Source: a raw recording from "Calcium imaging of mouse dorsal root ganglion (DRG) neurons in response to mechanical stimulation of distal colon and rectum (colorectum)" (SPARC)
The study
The authors remove mouse colorectum with its spinal nerves and T12 to S1 dorsal root ganglia (DRGs), keep them in 32–34 °C Krebs solution, and image whole ganglia to find which sensory neurons respond to mechanical and chemical stimulation of the attached colorectum, and in which ganglia they lie.

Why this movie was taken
It is one of many recordings across mice, ganglia and stimuli, not chosen for what it shows. It films the L6 DRG of mouse 20200616 (male, 20.7 weeks, zymosan group; the record does not explain the group). VGLUT2-Cre drives GCaMP6f, which brightens when calcium rises, in VGLUT2 sensory neurons; only a small share of a ganglion's neurons serve the colon. The file name suggests graded distension (15 to 60 mmHg); onset times are not recorded. Top: widefield fluorescence, reduced in size. Bottom: the same field, aligned, showing each spot's rise over baseline relative to its surroundings (black none, white 4%), lightly smoothed. It hides field-wide changes; movement, focus shifts, debris or dust can also light it up. One frame in 12 of 2100 was kept (175 frames, about 35 s, timed from this mouse's other recordings), so brief events can be missed. Scale not recorded.

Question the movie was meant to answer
Do any neurons in this ganglion change their calcium signal during the recording, and if so which, when and for how long?

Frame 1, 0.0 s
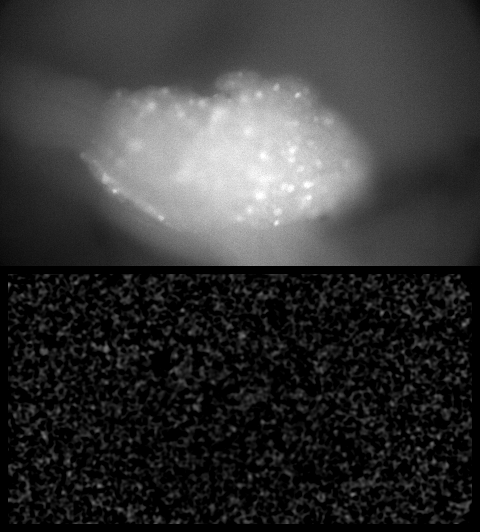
The L6 ganglion houses the cell bodies of sensory neurons whose axons run out to the periphery, a few of them to the colorectum, and centrally to the spinal cord. VGLUT2 neurons, the glutamatergic majority of DRG cells in other work, carry GCaMP6f here. When the colorectal wall is stretched, mechanically gated channels in the afferent endings depolarise them, and spikes travel up the axon into the ganglion. A spike invading a soma opens voltage-gated calcium channels, so GCaMP6f brightens within tens of milliseconds and fades over roughly a second as calcium is cleared. Graded distension would therefore probe which somata respond, at what threshold, and whether they adapt or keep firing.

At the start no neuron is detectably active. Several dozen compact bright spots, probably somata, stand out from the ganglion's diffuse glow, clustered toward one end and along its margins, but this is standing brightness: high reporter expression, raised resting calcium, shallow position or autofluorescence could each produce it. In the rise-over-baseline map none of them stands out, and the faint speckle is as strong over the surrounding bath and tissue as over the ganglion, as expected of camera noise. Deep neurons blur into the glow, so their silence is less certain.

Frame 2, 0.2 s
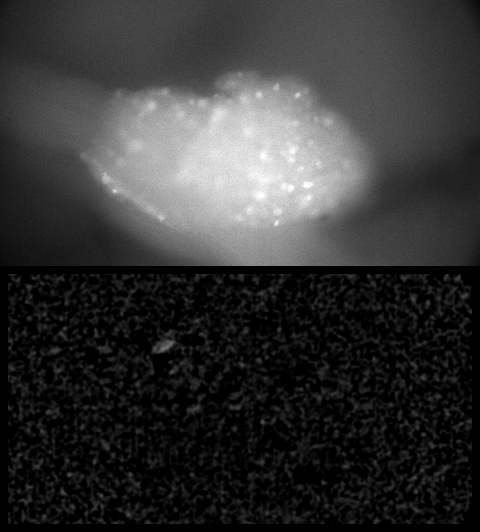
No neuron can yet be called active; the one local change lies outside the ganglion. A slanted patch brightens just beyond the ganglion's upper margin, reaching perhaps a third to half of the map's 4% range. It sits over the bath, more than a soma's width past the edge, with a dark area on its ganglion side. A spiking neuron should light up as a compact, rounded body over its own position. The ganglion itself has not moved measurably between these two frames, so a shifting bright edge is a poor explanation too. A particle drifting in the bath fits best.

The preparation is still joined to gut and nerve, but nothing here shows that distension has begun. The clustered somata toward the other end show no rise above noise, so the sensory neurons in focus are silent, or firing too little to detect.

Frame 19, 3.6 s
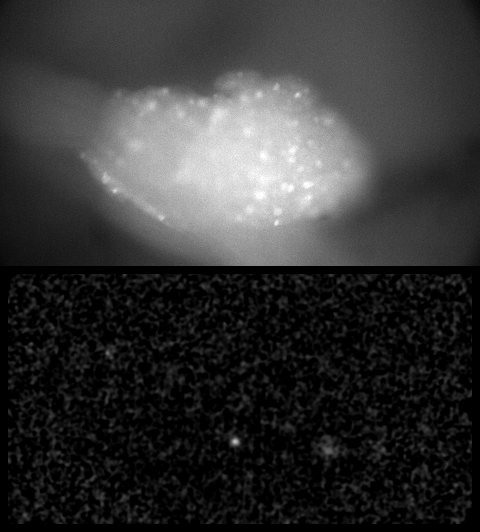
Two neurons have probably begun to signal, neither among the standing bright somata. Near the ganglion's far margin, beyond the clustered somata, a broad calcium rise appears at about 3.0 s and remains at 3.6 s, reaching perhaps a quarter of the 4% range. Its hazy outline suggests one or more deeper somata blurred by overlying tissue; holding its place for over half a second argues against drifting debris. By 3.6 s a sharper, soma-sized spot lights up in the mid-ganglion, averaging about 2.4%. It is only just detectable at 3.0 s and climbs through each kept frame, so calcium builds over about 0.6 s, as expected when a short run of spikes invades a soma.

Both cells presumably rest dim because calcium is low between spikes. Near-coincident onsets might reflect a shared distension step, but the ganglion has not moved, and spontaneous firing is at least as likely. A fainter glow at the opposite margin is uncertain.

The slanted patch drifts further out over the bath and vanishes by 1.4 s, as debris would.

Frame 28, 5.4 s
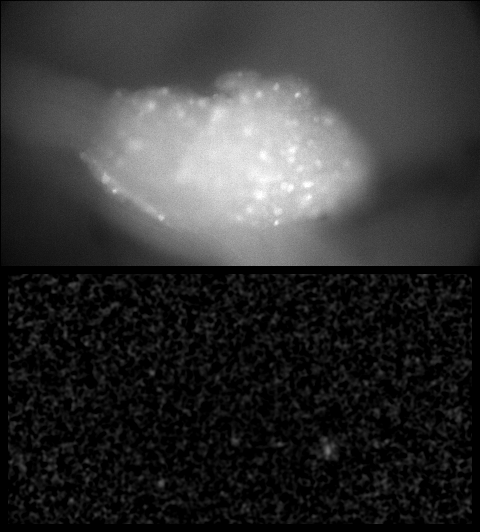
The mid-ganglion neuron has probably fired a short burst and then fallen silent. Its soma is brightest at 3.8 to 4.0 s, dims through 4.8 s and is near noise by 5.4 s. That smooth fall in one place fits spikes stopping while pumps and buffers clear calcium, with perhaps a few late spikes.

The deeper signal near the far margin behaves differently: its hazy rise has held for over two seconds, longer than a single spike's transient should last. Repeated firing would explain this, though a local focus or tissue shift is not excluded.

At about 4.7 s the whole ganglion moves slightly, by a small fraction of a soma's width. A pull from the attached gut, perhaps as it is first stretched, is a plausible cause. Both neurons began more than a second earlier, so that pull cannot have started them.

A weak rise at a standing bright spot on the ganglion's lower margin is present from about 3.8 s and grows to about 1.2% at 5.0 s. It may be a third neuron, or slight movement of a bright edge. The faint glow at the opposite margin was gone by 4.0 s, so it does not count as a response.

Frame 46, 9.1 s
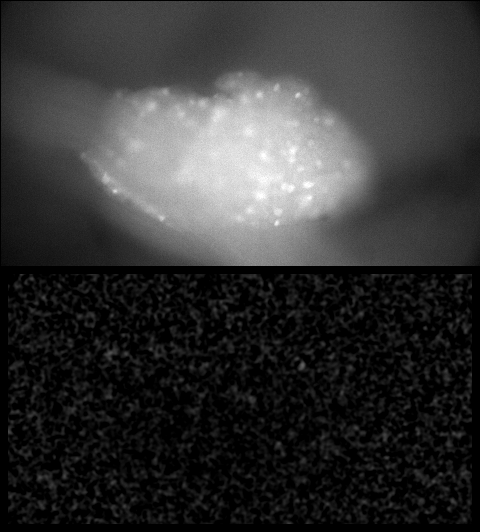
A neuron beside a standing bright soma at the upper margin has probably started firing in short bouts. Its calcium peaks three times, at about 6.0 s, at 7.6 s (about 2%) and at 9.1 s, and nearly vanishes between. The spot is compact, returns to the same place and has no dark partner, while the bright soma beside it stays steady. A moving bright edge should change both, so grouped spikes in a dim neighbouring soma explain it better. The ganglion has stayed slightly displaced since about 4.7 s; if that marks a stretch of the gut, this neuron may be answering it, but pressure is unseen.

The deeper site near the far margin has probably ended an episode of several seconds. Its hazy rise declines from about 5.6 s and is close to noise by 8.4 s. Spikes slowing before they stop would explain this; a local tissue shift remains possible.

Beside the clustered somata, a small spot rises slowly from about 5.2 s to 1.4% at 7.0 s and is still weakly raised at 9.1 s. It is a candidate responder. The lower-margin candidate falls close to noise by about 6.0 s.

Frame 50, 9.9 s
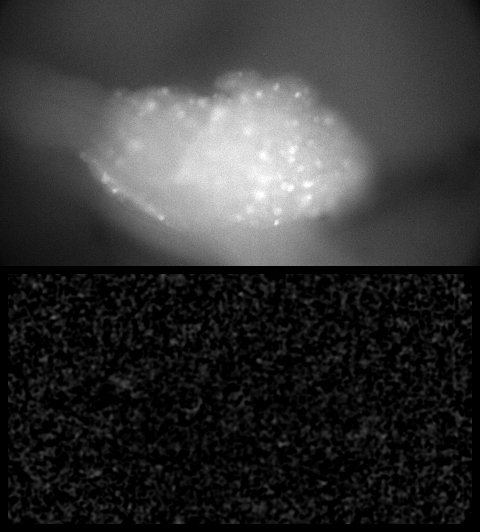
The ganglion is close to quiet: no soma shows a convincing new calcium rise, and neither the mid-ganglion neuron nor the deeper site near the far margin has fired detectably again. A few isolated spikes could be lost in this noise.

The upper-margin neuron's third bout fades from 9.3 s and is lost by about 9.7 s. At about 9.6 s the ganglion moves back from the displaced position it had held since about 4.7 s. The bouts therefore all fell within that roughly 5 s of displacement, as expected of an afferent that fires while its target is stretched and stops on release. One such coincidence is suggestive only.

The small spot beside the clustered somata lingers at under 1%, too weak to separate slow firing from drift.

At 9.7 to 9.9 s, a faint, broad patch appears in the ganglion's sparser end. A deep neuron could do this, but it barely exceeds the flicker. A thin arc appearing with it near mid-ganglion is not soma-shaped and suggests dust on the optics, revealed as the tissue moves.

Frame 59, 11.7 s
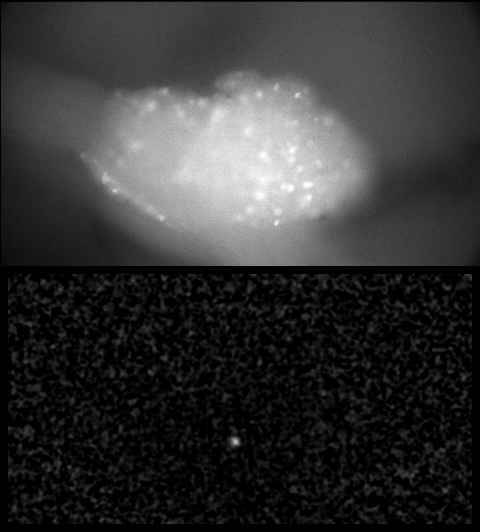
The mid-ganglion neuron has very probably begun firing again. Its calcium rise emerges by about 10.7 to 10.9 s, is clear by 11.1 s, and keeps climbing through 11.7 s to about 2.4%, while the spot stays compact and in place. One spike should drive GCaMP6f to its peak within tens of milliseconds, so a climb lasting about a second suggests repeated spikes adding calcium faster than the soma clears it. No standing bright soma marks this position, so the cell rests dim, and the lack of a dark partner argues against a shifting edge.

The spot is centred within a small fraction of a soma's width of the one that fired at 3.0 to 5 s, so this is almost certainly the same cell after about 5 s of quiet. The ganglion does not start to move again until about 11.4 s, after this rise has begun. Spontaneous firing, or an input other than the stretch that moves the ganglion, is therefore more likely than recruitment by a distension step.

The broad patch in the sparser end lingers weakly until about 11.3 s, then is lost in noise, as is the nearby arc.

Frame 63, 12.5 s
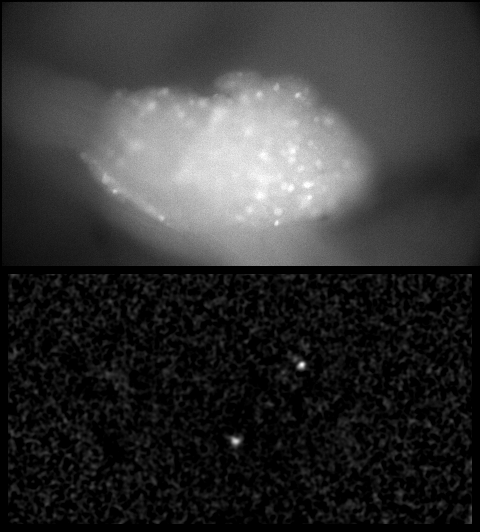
The upper-margin neuron has very probably resumed firing, while the mid-ganglion neuron continues. Beside the standing bright soma, the spot is barely visible at 11.9 s and climbs steadily to about 3% by 12.5 s, as repeated spikes load the soma. It is at the same place as the earlier bouts, and stronger. The ganglion moves into a displaced position from about 11.4 to 12.0 s, so the rise again follows a displacement within about half a second. A stretch of the gut could both tug the ganglion and excite this afferent; pressure is unseen. Movement alone would not do it: a shift of the size seen would change this spot by well under 1%, and the bright soma beside it stays level.

The mid-ganglion neuron stays near 2.8% in place throughout, almost 2 s after onset. With no decay, it is probably still firing, with calcium entry roughly balancing clearance. It began before the displacement, so the two neurons probably do not share one trigger. The other clustered somata remain within noise.

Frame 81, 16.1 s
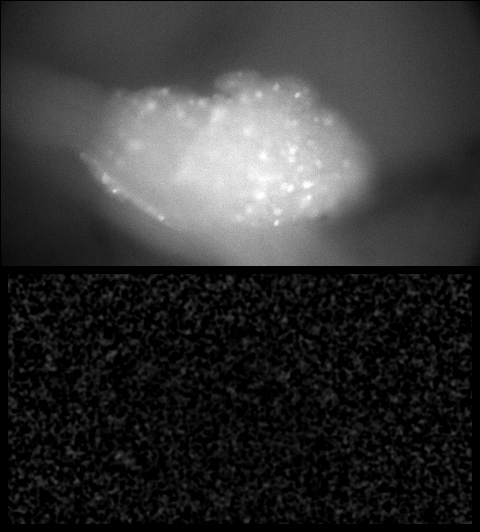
Both neurons have fallen quiet, on different schedules. The mid-ganglion neuron peaks at about 12.7 s, then declines smoothly, at half by about 14.1 s and near noise by 15.5 s. A fall this long exceeds clearance after a sudden stop, so its spikes probably thinned out over a second or so.

The upper-margin neuron behaves like a slowly adapting afferent. Its calcium eases from 3.3% at 12.7 s to about 2% at 14.9 s, recovers briefly at 15.3 s, then drops from 15.5 s and is almost gone by 16.1 s, when the ganglion moves back. It has therefore fired through one displacement of about 5 s, sagging during it and stopping at its end. This timing supports a link to gut stretch, with pressure still unseen. The mid-ganglion neuron stops seconds earlier, in keeping with a separate trigger.

In the sparser end, a compact spot flashes at 12.9 to 13.5 s, reaching 1.3% and clearing within about half a second. One or a few spikes in a single neuron would look like this.

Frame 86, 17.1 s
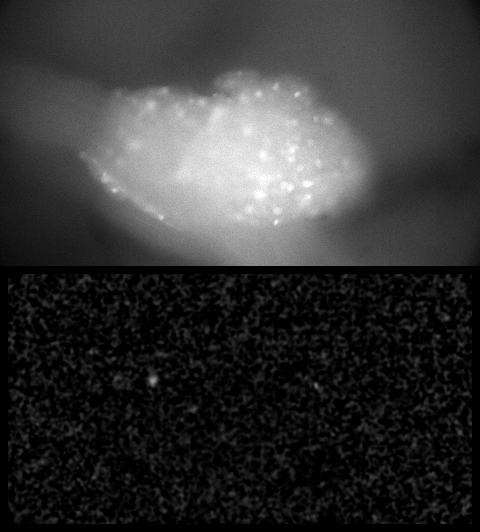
A neuron in the ganglion's sparser end, away from the clustered somata, has probably begun firing. Its calcium rise is weak at 16.7 s, clear by 16.9 s and about 2% at 17.1 s, while the spot stays compact, rounded and in place. Growth over about 0.4 s suggests several spikes adding calcium faster than the soma clears it. The cell lies beside a standing bright soma, not on it. It sits where the brief flash occurred at 12.9 to 13.5 s, so it is almost certainly the same neuron firing a longer burst. The ganglion moved back at about 16.1 s and shifts slightly here, but that shift would change this spot by only about half a percent. The burst falls between displacements, so sustained stretch is not its obvious cause.

A smaller spot rises from about 16.1 s at a small bright soma near the upper margin of the clustered end, reaching about 1.3% at 16.9 s. It precedes the slight frame shift at 16.7 s, so slow firing is as plausible as a moving edge. The mid-ganglion and upper-margin neurons are silent.

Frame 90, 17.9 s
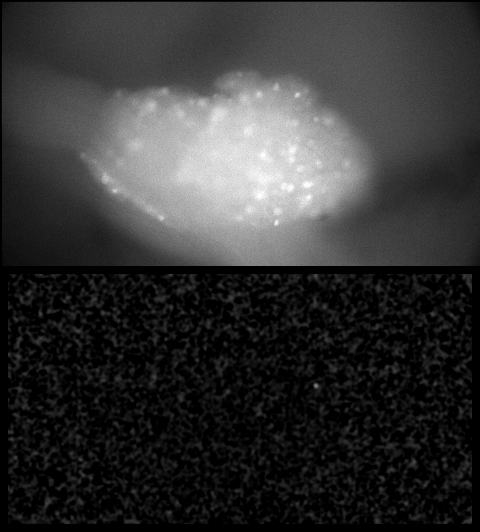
The neuron in the ganglion's sparser end has very probably fired a short burst and stopped. Its calcium signal peaks at about 17.3 s, is clearly falling at 17.5 s and is near noise by 17.9 s, so the episode lasts only about a second. The compact spot stays in place as it rises and falls, as a soma filling with calcium and then clearing it should. The fall, with a half-time of about 0.4 s, is faster than the mid-ganglion neuron's and is what GCaMP6f should show when a few spikes end cleanly. It starts before the frame shifts at 17.7 s, so movement is not needed to explain it.

The small bright soma near the upper margin of the clustered end dips slightly at 17.5 s, to about 0.8%, then rises again to 1.2% at 17.9 s without returning to baseline. The dip is within noise, so its weak rise is best read as continuing. No other soma shows a convincing rise.

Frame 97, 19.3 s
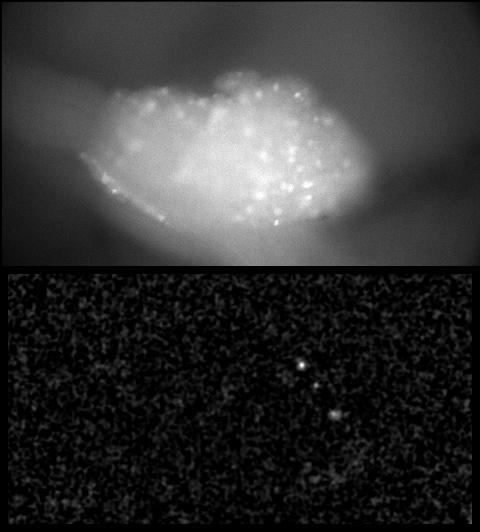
The upper-margin neuron has very probably started another bout. Its spot is faint at 17.9 s, clear at 18.1 s, climbs to nearly 3% by 18.7 s and holds through 19.3 s. The ganglion returns to a displaced position at about 17.9 s, so for the third time this neuron's firing follows a displacement almost at once. The climb takes nearly a second, longer than the displacement itself, as expected of spikes loading the soma until entry balances clearance. A stretch-sensitive ending in the gut wall would explain this repeat, although pressure is unseen.

A neuron among the clustered somata may have just joined it. Its rise, over a spot with no standing bright soma, is faint at 19.1 s and about 2% at 19.3 s, quick enough for spike-driven calcium entry. It begins about 1.2 s into the displacement, and needs to persist.

The small bright soma nearby stays raised, at 1.1 to 1.4%, with no step as the ganglion moves. Weak haze toward the lower margin from 18.9 s, and a faint patch in the sparser end around 18.5 s, remain uncertain.

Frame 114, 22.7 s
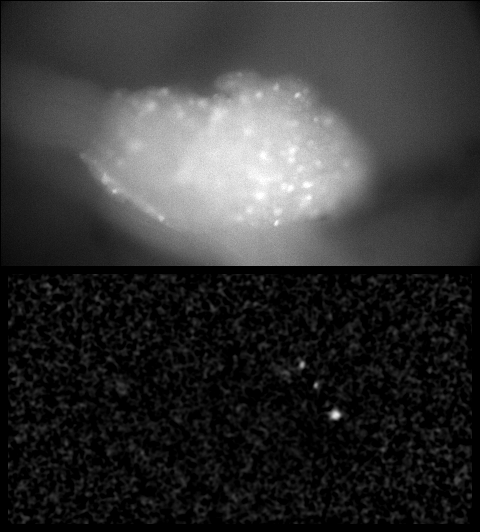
The neuron among the clustered somata is now confirmed as a responder, giving the strongest calcium signal so far. Its rise fills out into a compact, rounded soma by 19.9 s and saturates the map until about 21.3 s, then dims to about 3.3% by 22.7 s. In the unclipped fluorescence it peaks at about 6 to 8% near 20.5 s and falls steadily afterwards. GCaMP6f should fade much sooner after one spike, so this cell is very probably firing repeatedly, at a falling rate.

The upper-margin neuron stays active but in waves, dipping at 20.3 and 21.3 s and recovering at 20.9 and from 21.7 s. These waves do not follow the small frame shifts, so they more likely reflect grouped spikes during maintained stretch than movement. The ganglion stays displaced until about 22.6 s.

The small bright soma nearby climbs slowly, from about 1.2% to 1.9% near 21.3 s, then eases slightly. A slow ramp in one small soma fits low-rate firing or a gradual calcium rise better than a single position change, though focus drift is not excluded. The weak lower-margin haze lingers near noise and does not count as a response.

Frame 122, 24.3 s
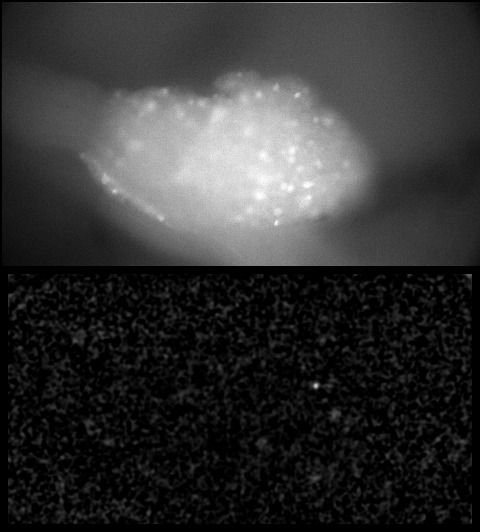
The neuron among the clustered somata has very probably stopped firing, or slowed sharply, after about 4 s of activity. Its calcium signal is still about 3% at 22.9 s, halves by 23.7 s, and flattens at about 1% by 24.3 s. The fall fits pumps and buffers clearing calcium from a loaded soma; the residue may mean occasional spikes or slow final clearance.

The upper-margin neuron's bout ends too. Its calcium falls from 2.3% at 22.5 s to about 0.6% at 23.3 s and is lost by about 24 s. The ganglion moves back at about 22.6 s, so for the third time this neuron goes quiet as a displacement ends. The decline outlasts the movement by about a second, as calcium clearance should and a shifting edge should not.

The small bright soma continues its slow climb, to about 2.1% by 24.3 s, with no step when the ganglion moves. That independence weakens displacement as its cause; slow firing or a gradual calcium rise is now at least as likely. A weak patch in the sparser end fades by 23.7 s and does not count as a response.

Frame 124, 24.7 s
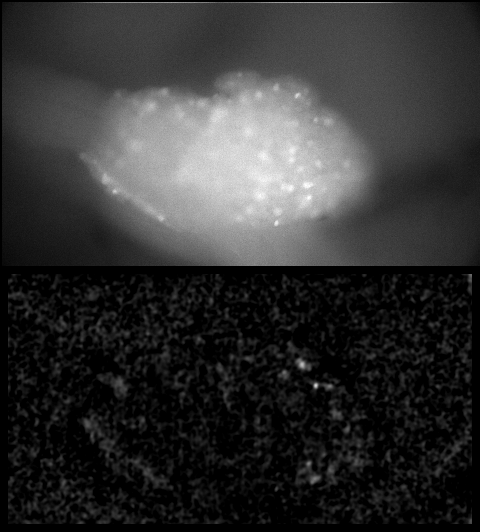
The ganglion has moved into its largest displacement so far, and the upper-margin neuron has probably begun its fourth bout. Its calcium climbs from about 0.4% at 24.3 s to 2.3% at 24.7 s, in the same compact place, starting with the movement as in the earlier bouts. A strong stretch of the gut could both pull on the ganglion and drive this afferent; pressure is unseen.

Much else that brightens here is movement. Thin streaks and crescents appear together along the lower margin of the sparser end, around several clustered somata and on the bright neighbour of the small bright soma. They follow existing edges and arrive at once, whereas separate neurons should light up as individual rounded bodies. The whole field, bath included, also dims by about 4 to 8%, so light or focus has changed too. This makes the start of the upper-margin bout less certain than earlier ones.

The small bright soma stays near 2.1% without a step. Among the clustered somata, the confirmed responder shows no convincing new burst, though weak firing could be masked.

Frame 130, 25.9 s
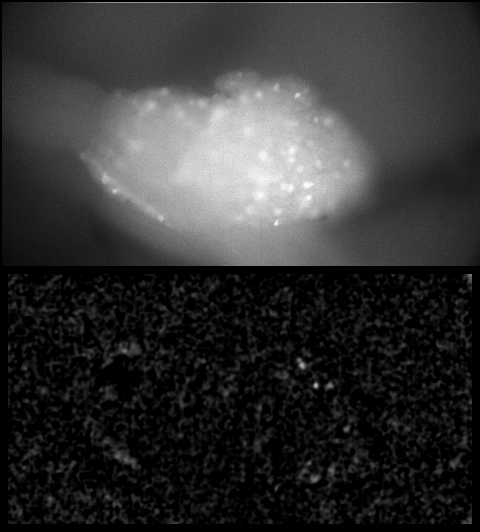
The upper-margin neuron very probably keeps firing while the displaced ganglion settles. Its calcium climbs to about 3.1% at 25.3 to 25.5 s, then eases to 2% by 25.9 s. That continued climb, almost a second after the ganglion moved, fits spikes loading the soma. A second lobe beside it is the edge of the standing bright soma, which also brightens by up to 2% here. Movement or focus thus adds to the picture, but the neuron's own spot remains the stronger part.

The rest behaves like displaced structures. In the sparser end, a patch fades by 25.3 s, and from 25.7 s a dark area with a bright rim replaces it, more like dust or a shadow on the optics than a soma. The lower-margin streak shortens along its bright edge. The bright neighbour of the small bright soma, and spots in the lower cluster, stay raised from the moment of movement without rising or decaying like calcium signals. The field's dimming has mostly lifted by 25.9 s.

The small bright soma itself stays near 2% as before. The confirmed clustered responder decays slowly below 1%.

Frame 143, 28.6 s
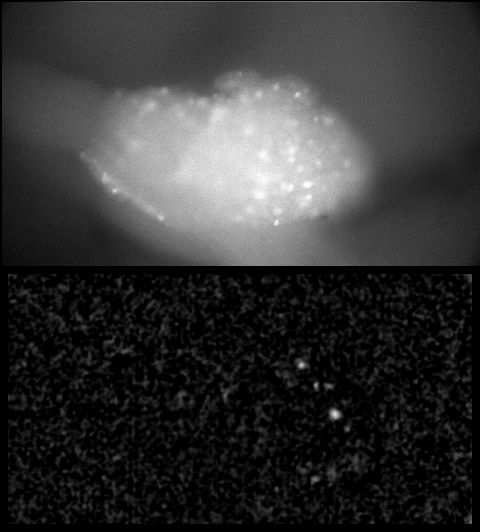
The neuron among the clustered somata has very probably begun firing again. Its calcium is near noise at 28.0 s, about 0.8% at 28.2 s and about 2.9% by 28.6 s, in a compact, rounded soma. A rise within about 0.5 s fits spikes opening calcium channels. It has no standing bright soma beneath it, and its centre matches the earlier confirmed responder, so it is almost certainly the same cell. It starts about 4 s into the current displacement, long after the ganglion moved, so movement is unlikely and an immediate response to stretch is not evident.

The upper-margin neuron stays active throughout, at about 2 to 2.5%, as one compact spot. Firing has now lasted about 4 s while the ganglion stays displaced, as in its earlier bouts.

The displaced edges mostly settle: the lower-margin streak fades by about 27 s and the dark, rimmed patch shrinks, while the bright neighbour of the small bright soma and a spot in the lower cluster hold a fixed level, as displacement would. The small bright soma eases to about 1.5%.

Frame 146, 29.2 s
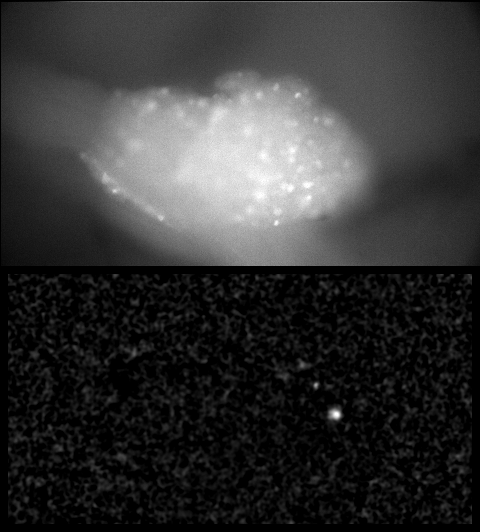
The neuron among the clustered somata very probably keeps firing. Its calcium signal does not decay after 28.6 s but strengthens to about 3.6% by 29.2 s, while the soma stays compact and in place. After a single spike GCaMP6f should already be falling 0.6 s later, so calcium entry from repeated spikes is probably still outpacing clearance.

The upper-margin neuron is stopping. Its calcium falls from 2.3% at 28.6 s to 1.2% at 29.2 s as the ganglion moves back at about 29.1 s. For the fourth time its firing ends with the displacement, after about 5 s. The bright partner of the small bright soma and the haze near the lower margin of the clustered end drop together with the movement, which supports displacement as their cause. The dark, faintly rimmed patch in the sparser end is still visible, and its circular rim again suggests dust or a shadow rather than cells.

The small bright soma holds at about 1.6% through this movement, so it does not behave like its displaced neighbour. Slow firing or a lasting calcium rise remains possible.

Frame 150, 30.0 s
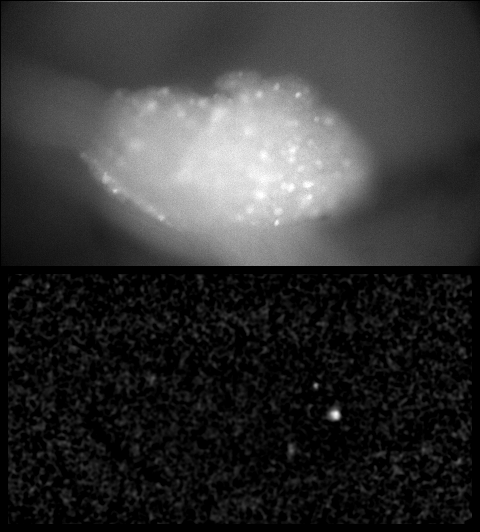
The neuron among the clustered somata very probably keeps firing. Its calcium signal stays at about 3.4 to 3.7% from 29.2 to 30.0 s, more than 1.4 s after it was first clearly seen, in the same compact, rounded soma. With no visible decay, calcium entry from repeated spikes probably still balances clearance. It holds steady while the ganglion finishes moving back, so it needs no maintained displacement and is not caused by movement.

The upper-margin neuron's signal fades smoothly, from 1.2% at 29.2 s to 0.4% at 30.0 s. The ganglion's return was quicker than this, so the tail looks like calcium being cleared after spikes stop. The small bright soma stays near 1.5%.

In the sparser end, a weak spot flashes at 29.8 to 30.0 s, reaching about 1.1% at the site of the earlier bursts. One or a few spikes there are likely. Beginning at 29.8 s, a weak, elongated spot also appears beside a pair of standing bright somata in the lower part of the cluster. A brief discharge or a shifting bright edge could cause it.

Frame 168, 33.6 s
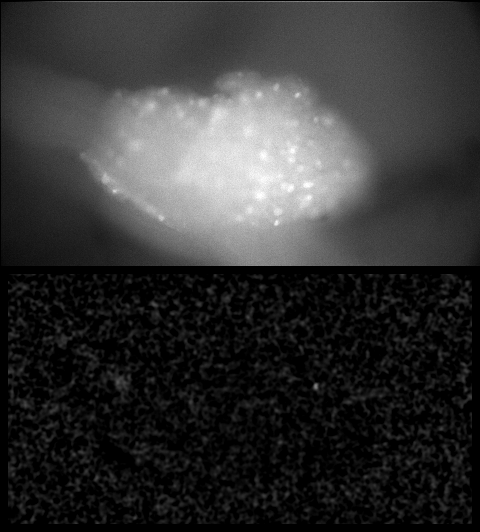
The neuron among the clustered somata has very probably wound down its firing, ending an episode of roughly 4 to 5 s. Its calcium signal is still about 3.2% at 30.6 s, declines steadily through 1.5% at 32.4 s and is near noise by 33.6 s. That decline, over about 3 s, is longer than clearance alone should take, so spikes probably slowed before stopping. The ganglion has been back in place since about 29.1 s, so a release of stretch does not explain the timing.

The sparser-end neuron has very probably fired again. Beside its standing bright neighbour, a compact spot appears by 31.2 s, strengthens to about 3% at 32.2 s and fades over the next 0.8 s. A ramp and rounded fall in place fit repeated spikes followed by clearance, and no frame shift is needed to explain the loss. Its position matches the earlier bursts in this end, so this is almost certainly one cell. The broad haze nearby at 33.6 s is not soma-shaped.

The elongated lower-cluster spot fades by about 30.8 s, too brief and weak to interpret. The small bright soma stays raised at 1.1 to 1.8%.

